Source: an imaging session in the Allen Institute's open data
# A nearly silent patch of visual cortex doubles its activity when the eye turns aside

One neuron in this mouse's primary visual cortex answered only 11% of the flashes of its favourite picture, and looked like just another unreliable cell. Yet when the eye rested toward one end of its range, the cell answered 57 of 86 flashes. When the eye was in its usual range, it answered none of 363.

This was an extreme case, but about a quarter of the recorded cells showed a dependence on eye position, and most of them favoured the same side. After long training on eight pictures, this patch of excitatory cells met them with very little activity, more than half of it from five neurons. What the others did depended heavily on where the eye pointed and whether it had just moved.

## The circuit and the experiment

Excitatory cells in layer 2/3 of primary visual cortex (V1) combine input from layer 4 with local excitation and feedback, and pass the result to higher visual areas. Each responds to a limited part of the retinal image, its receptive field, and is suppressed by stimulation of the surround. Inhibitory cells keep them quiet. One class, the somatostatin cells, supplies much of the surround suppression. Another, the VIP cells, inhibits the somatostatin cells and can thereby release the excitatory ones.

This session followed 112 excitatory cells, 175 µm deep, in a four-month-old female mouse expressing the calcium indicator GCaMP6f. She had been trained to lick when a repeating picture changed, and had seen these eight pictures in 26 earlier sessions. This was her first session of watching them passively, with the lick spout withdrawn and no reward. For an hour, a picture appeared for 250 ms every 750 ms, with grey in between. It changed identity 359 times and was omitted 201 times. Five minutes of grey came before and after, followed by ten repeats of a 30-second film. Her head was fixed above a wheel, and she ran during 37% of the flashes.

A "transient" below is one detected rise in a cell's calcium, and "activity" is the summed size of such rises. Under comparable imaging conditions most single spikes and spike pairs go undetected (Huang and colleagues, eLife, 2021), so a silent cell here is one that is not bursting. Ranges in brackets are 95% confidence intervals.

## Five cells supply most of the activity

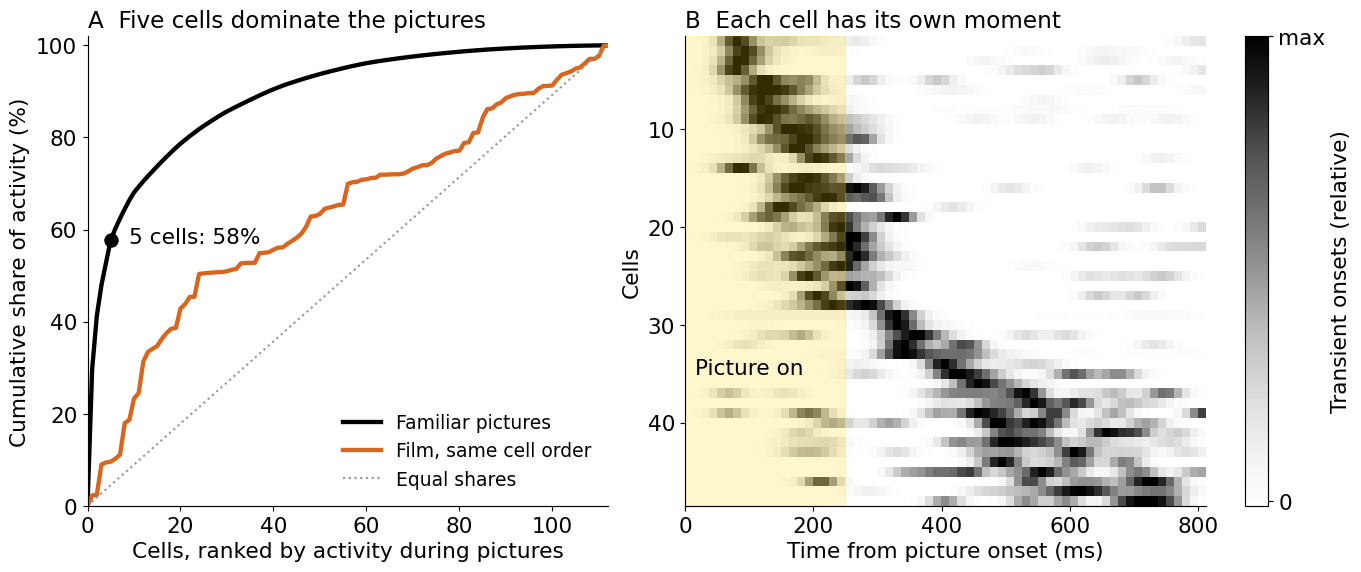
During the pictures the median cell produced 0.7 transients per minute, while 80 flashes went by. The average flash cycle recruited 2.1 of the 112 cells, and 21% recruited none. A typical transient raised fluorescence by 43%, and the largest tenth exceeded 133%. One cell supplied 30% of all activity, and five supplied 58% (panel A), or 39% if transients are counted regardless of size. Four of these five were selective for pictures. The fifth fired in the gaps between them.

The other 107, the quiet cells, averaged 1.0 transient per minute during pictures, compared with 0.6 on the grey screen before and 1.1 on the grey screen after. Their rare transients were nevertheless orderly. In the whole population, 74 cells distinguished the pictures better than chance, although the median such cell answered only 5% of the flashes of its best picture. The four dominant picture cells identified which picture was on the screen on 38% of held-out flashes, against 12.5% by chance. The remaining 108 cells together reached 31%, and the whole population 49%.

Dominance depended on the stimulus. During the film the same five cells supplied only 10% of activity, while the film's own five busiest supplied 30%. The quiet cells doubled their rate. Half of all cells, 56, followed the film reproducibly, and picture-selective cells were no more likely to do so than the others. Some of the increase may reflect the animal's state, because activity was already rising in the preceding grey period.

Familiar pictures are known to recruit fewer excitatory cells than new ones in this task (Garrett and colleagues, eLife, 2020). One plausible mechanism is strong inhibition, which would let a cell burst only when the picture matches its inputs unusually well. With no new pictures in this session, the contribution of learning cannot be measured here.

## The response continues long after the picture has gone

For its best picture, each cell had its own moment in the flash cycle (panel B, where cells are ordered on half of their transients and shown with the other half). Of 48 cells with enough responses to time, only nine typically began within 150 ms of picture onset, the fastest at about 90 ms. Nineteen began between 150 and 310 ms. The other 20 began later still, in the grey interval. A typical cell placed the middle half of its transients within a 92 ms window, and its preferred delay differed by only about 20 ms between its earlier and later responses.

The delay could change with the picture, however. Of 30 cells that could be timed on more than one picture, seven shifted by over 100 ms. One dominant cell began at about 140 ms for one picture and at 460 ms for another.

The busiest cell of all responded to the picture's disappearance. It began about 75 ms after offset, with the middle half of its onsets packed into 33 ms. It answered 83% of the flashes of its best picture and none of the 17 omissions of that picture, so it needed a real stimulus and did not simply keep time with the rhythm.

Prompt offset responses probably arise because the return to grey is itself a contrast step: where a bright patch vanishes, the screen darkens. Responses that come 200 ms or more after offset more plausibly reflect rebound from inhibition. Either way, the grey interval carries information about the picture that has just ended.

## Eye position predicts which cells respond

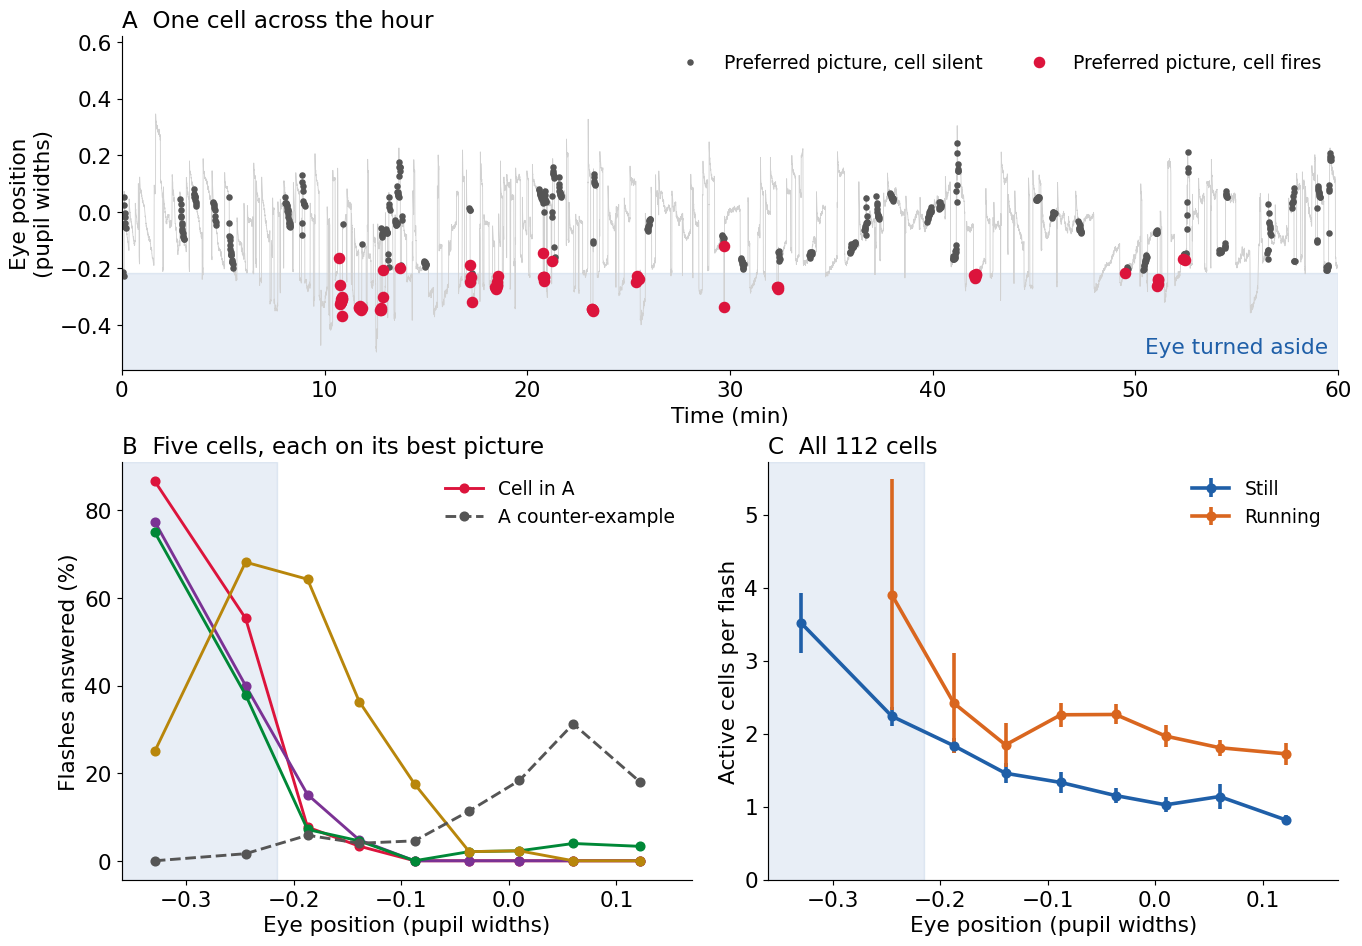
The eye crept slowly for seconds at a time and then jumped horizontally in a saccade. In the figure, its position is given in pupil widths, with zero at its typical position during running. On 63% of flashes it lay in a usual range, from 0.1 pupil widths below zero upward. On 16% it was "turned aside", more than about 0.2 pupil widths below zero. This happened mostly while the mouse stood still.

The cell described at the start (panel A) fired on visits to that side from about the tenth minute to beyond the fiftieth. It remained strictly selective there, ignoring the other seven pictures. Among 38 picture-selective cells with enough responses to test, 28 depended on eye position after allowing for running, pupil size, repetition, elapsed time and brain movement. By the equivalent test, only 14 depended on running and pupil size. Of the 28, 23 responded more often with the eye turned aside. A few did the reverse, and at least one peaked at an intermediate position (panel B).

The effect held on fresh trials. The dozen or so quiet cells that responded best with the eye turned aside in one half of the data answered 33–42% of such flashes of their best picture in the other half. With the eye in its usual range, they answered 1–3%.

A shifting retinal image should make some cells gain and others lose. The surprise is that gains far outweighed losses on one side (panel C). In the stationary mouse, at least two seconds after any saccade, a flash recruited 2.6 cells with the eye turned aside and 1.1 in the usual range, a ratio of 2.3 (2.0–2.7). Eighty cells fired more often and 28 less, with ten cells supplying about half of the gain. All eight pictures showed the increase, as did every quarter of the hour, and it was still twofold more than eight seconds after a saccade. The flash response of the neuropil, the surrounding mesh of axons and dendrites, grew two- to threefold.

Arousal is an unlikely cause, since the pupil was the same size in the two positions. The brain sat slightly differently when the eye was turned, but the ratio remained about two at matched displacement. The cells' resting brightness was also essentially unchanged, which argues against a shift of focus.

The cause is open. One guess is that the circuit has learned to suppress these pictures at the retinal position where it usually meets them, so that a displaced picture is partly new. Another is that turning the eye carries the receptive fields toward the edge of the screen, which would add a contour and weaken surround suppression. A third is a non-visual signal of eye position or posture. One observation counts against learned suppression as the whole story: quiet cells were also about twice as active on plain grey with the eye turned aside, though that rests on only seven fixations, one of which supplied three quarters of the time.

## The eye masks the effect of running but does not explain drift

Running is known to strengthen visual responses in mouse V1, and here it raised activity per flash by a factor of 1.45 (1.2–1.7). But running also brought the eye back to its usual range, where cells responded least. At matched eye position, running raised activity by a factor of 2.1 (1.7–2.5). The two influences partly cancelled. Some cells that appeared to be shut down by running were simply cells whose preferred eye position rarely occurred during a run. The underlying gain is commonly attributed to neuromodulators and to disinhibition by VIP cells, neither of which was measured here.

The cells' preferences were only partly stable. Three of the four dominant picture cells kept the same best picture in every quarter of the hour. The fourth swapped between two pictures that it answered almost equally often. Among all 74 selective cells, only 36 had the same best picture in both halves of the hour. Sparse firing explains most of the disagreement, since random halves agreed for only 44 cells, but the shortfall exceeds chance and suggests some drift.

The eye was turned aside twice as often in the first half as in the second, yet random halves given the same imbalance still agreed for about 43 cells. The drift therefore has another source, perhaps slow changes in adaptation or alertness. Gaze had an effect of its own. Dividing the flashes by eye position instead of time cut agreement to 24 cells, or about 30 with running balanced between the two sets. Preferences thus changed at least as much with gaze as with the passage of an hour.

## Saccades recruit more cells than picture changes do

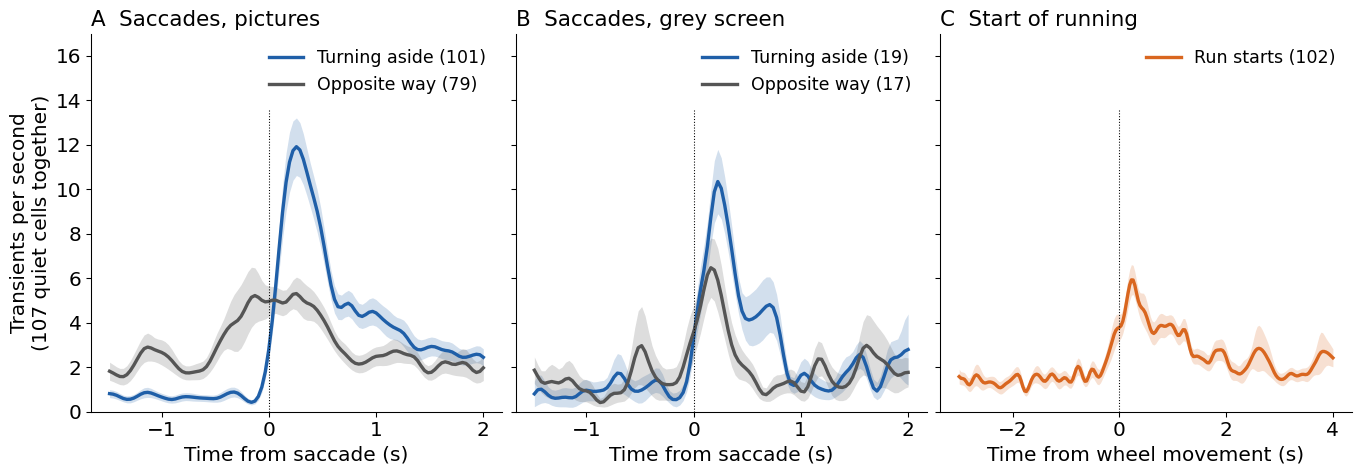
When the resting mouse made a saccade toward the turned-aside position, the quiet cells together jumped from 0.9 to 10 transients per second over the next half second (panel A; shading shows standard errors). About six cells fired in that time, compared with about two after a change of picture. Saccades the other way, which often accompanied the start of a run, were followed by half that rate, and most of their rise came before the eye moved.

Most of the crowded moments in the hour coincided with eye movements. Ten or more cells fired together in 65 flash cycles, where independent cells would have produced fewer than one such cycle. Two thirds of these lay close to a saccade, compared with 11% of all flashes.

The burst did not need a picture. On plain grey, 19 saccades toward the turned-aside position raised the rate from 0.7 to 7.4 transients per second (panel B). The brain does jolt during saccades, but similar jolts without a saccade barely raised the rate. The transients also had the same fast rise and slow decay as those at other times, as expected of real firing.

Other work shows that mouse V1 receives a direction-specific, non-visual saccade signal from the pulvinar nucleus of the thalamus, which arrives in the upper layers (Miura and Scanziani, Nature, 2022). That pathway is a good candidate here. The screen's edges still sweep across the retina on grey, however, and head-fixed mice attempt head turns with their saccades (Zahler and colleagues, eLife, 2021). Visual and bodily contributions therefore remain possible.

The quiet cells also stirred just before the mouse ran (panel C). Across 102 starts, their rate rose 1.9-fold (1.3–2.7) in the half second before the wheel moved and 3.6-fold in the half second after. This is weak evidence for motor preparation. A saccade fell within a second of 78 of the starts, and in the 47 starts with no preceding saccade the early rise was only 1.3-fold (0.8–2.2). The burst after the start survived even without a saccade. Much of the apparent anticipation probably reflects movements of eye and body that had already begun.

## One excitatory cell behaves like a VIP interneuron

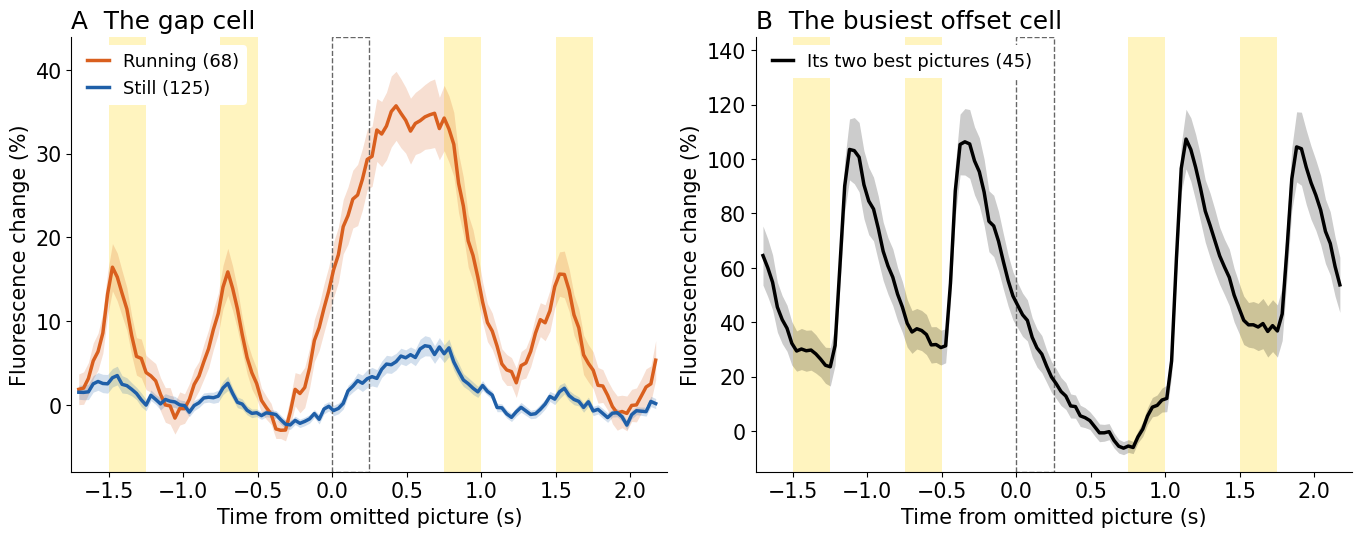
The fifth dominant cell was silenced by all eight pictures. It resumed firing late in the grey interval, typically about 120 ms before the next flash was due, and was then cut off again. When a flash was omitted (dashed box; yellow marks real pictures), its fluorescence kept climbing and stayed high until the next picture arrived (panel A). The busiest offset cell simply fell silent (panel B).

This gap cell depended strongly on locomotion. It produced 26 transients per minute during running and fewer than four at rest, and it built up over two to three seconds after a run began. It fired on 72% of omissions during running and 25% at rest. Eight other cells also had excess activity during omissions, but none fired on more than 14% of them.

Suppression by familiar pictures and ramping through omissions are characteristic of VIP cells in this task, and such ramping is rare among excitatory cells (Garrett and colleagues, 2020). This cell's identity rests on its genetic label alone. It may share the inputs that drive VIP cells, or be unusually sensitive to the disinhibition they provide.

It need not be predicting anything. During running it fired 36 transients per minute on steady grey, when no picture was due, and only two per minute during the film. The simplest account is a steady running-related drive that visual patterns shut off. A 2026 study of passively viewing mice in Science Advances likewise attributed cortical ramps to relaxation after a stimulus. One result goes beyond simple release: during omissions the cell's fluorescence rose 1.8 times (1.4–2.4) as far above rest as it did on steady grey at the same running speed. Rebound from inhibition could produce that overshoot, but so could an expectation signal, and the fixed rhythm cannot separate them.

## A change of picture gives a brief, modest boost

With no reward at stake, a changed picture still evoked 1.3 times (1.2–1.5) the activity of a well-repeated one. The advantage was gone by the next flash. It lay mainly in the first 310 ms, where the ratio was 1.5, against 1.2 afterwards. It was also uneven. The second-busiest cell, an onset responder, more than doubled its response, while the busiest offset cell showed little change. The quiet cells shared in the boost, gaining a factor of 1.2 over the whole cycle and 1.5 in the early response.

The same picture returning after an omission also gained a factor of 1.5 in the early response. A longer rest thus did as much as a new identity. This fits recovery from short-lived adaptation in the pathways that carry each picture, and requires no dedicated change detector.

## What this session adds

These results come from one patch of cortex in one mouse. They show a population whose rare bursts are often tied to a particular picture, delay and eye position, so that a good part of its apparent unreliability is predictable. Why the patch favoured one side remains unknown. Shifting familiar and unfamiliar pictures across the screen, and comparing them at the same eye position, would show whether this cortex has learned to ignore a picture only where it usually falls on the retina.

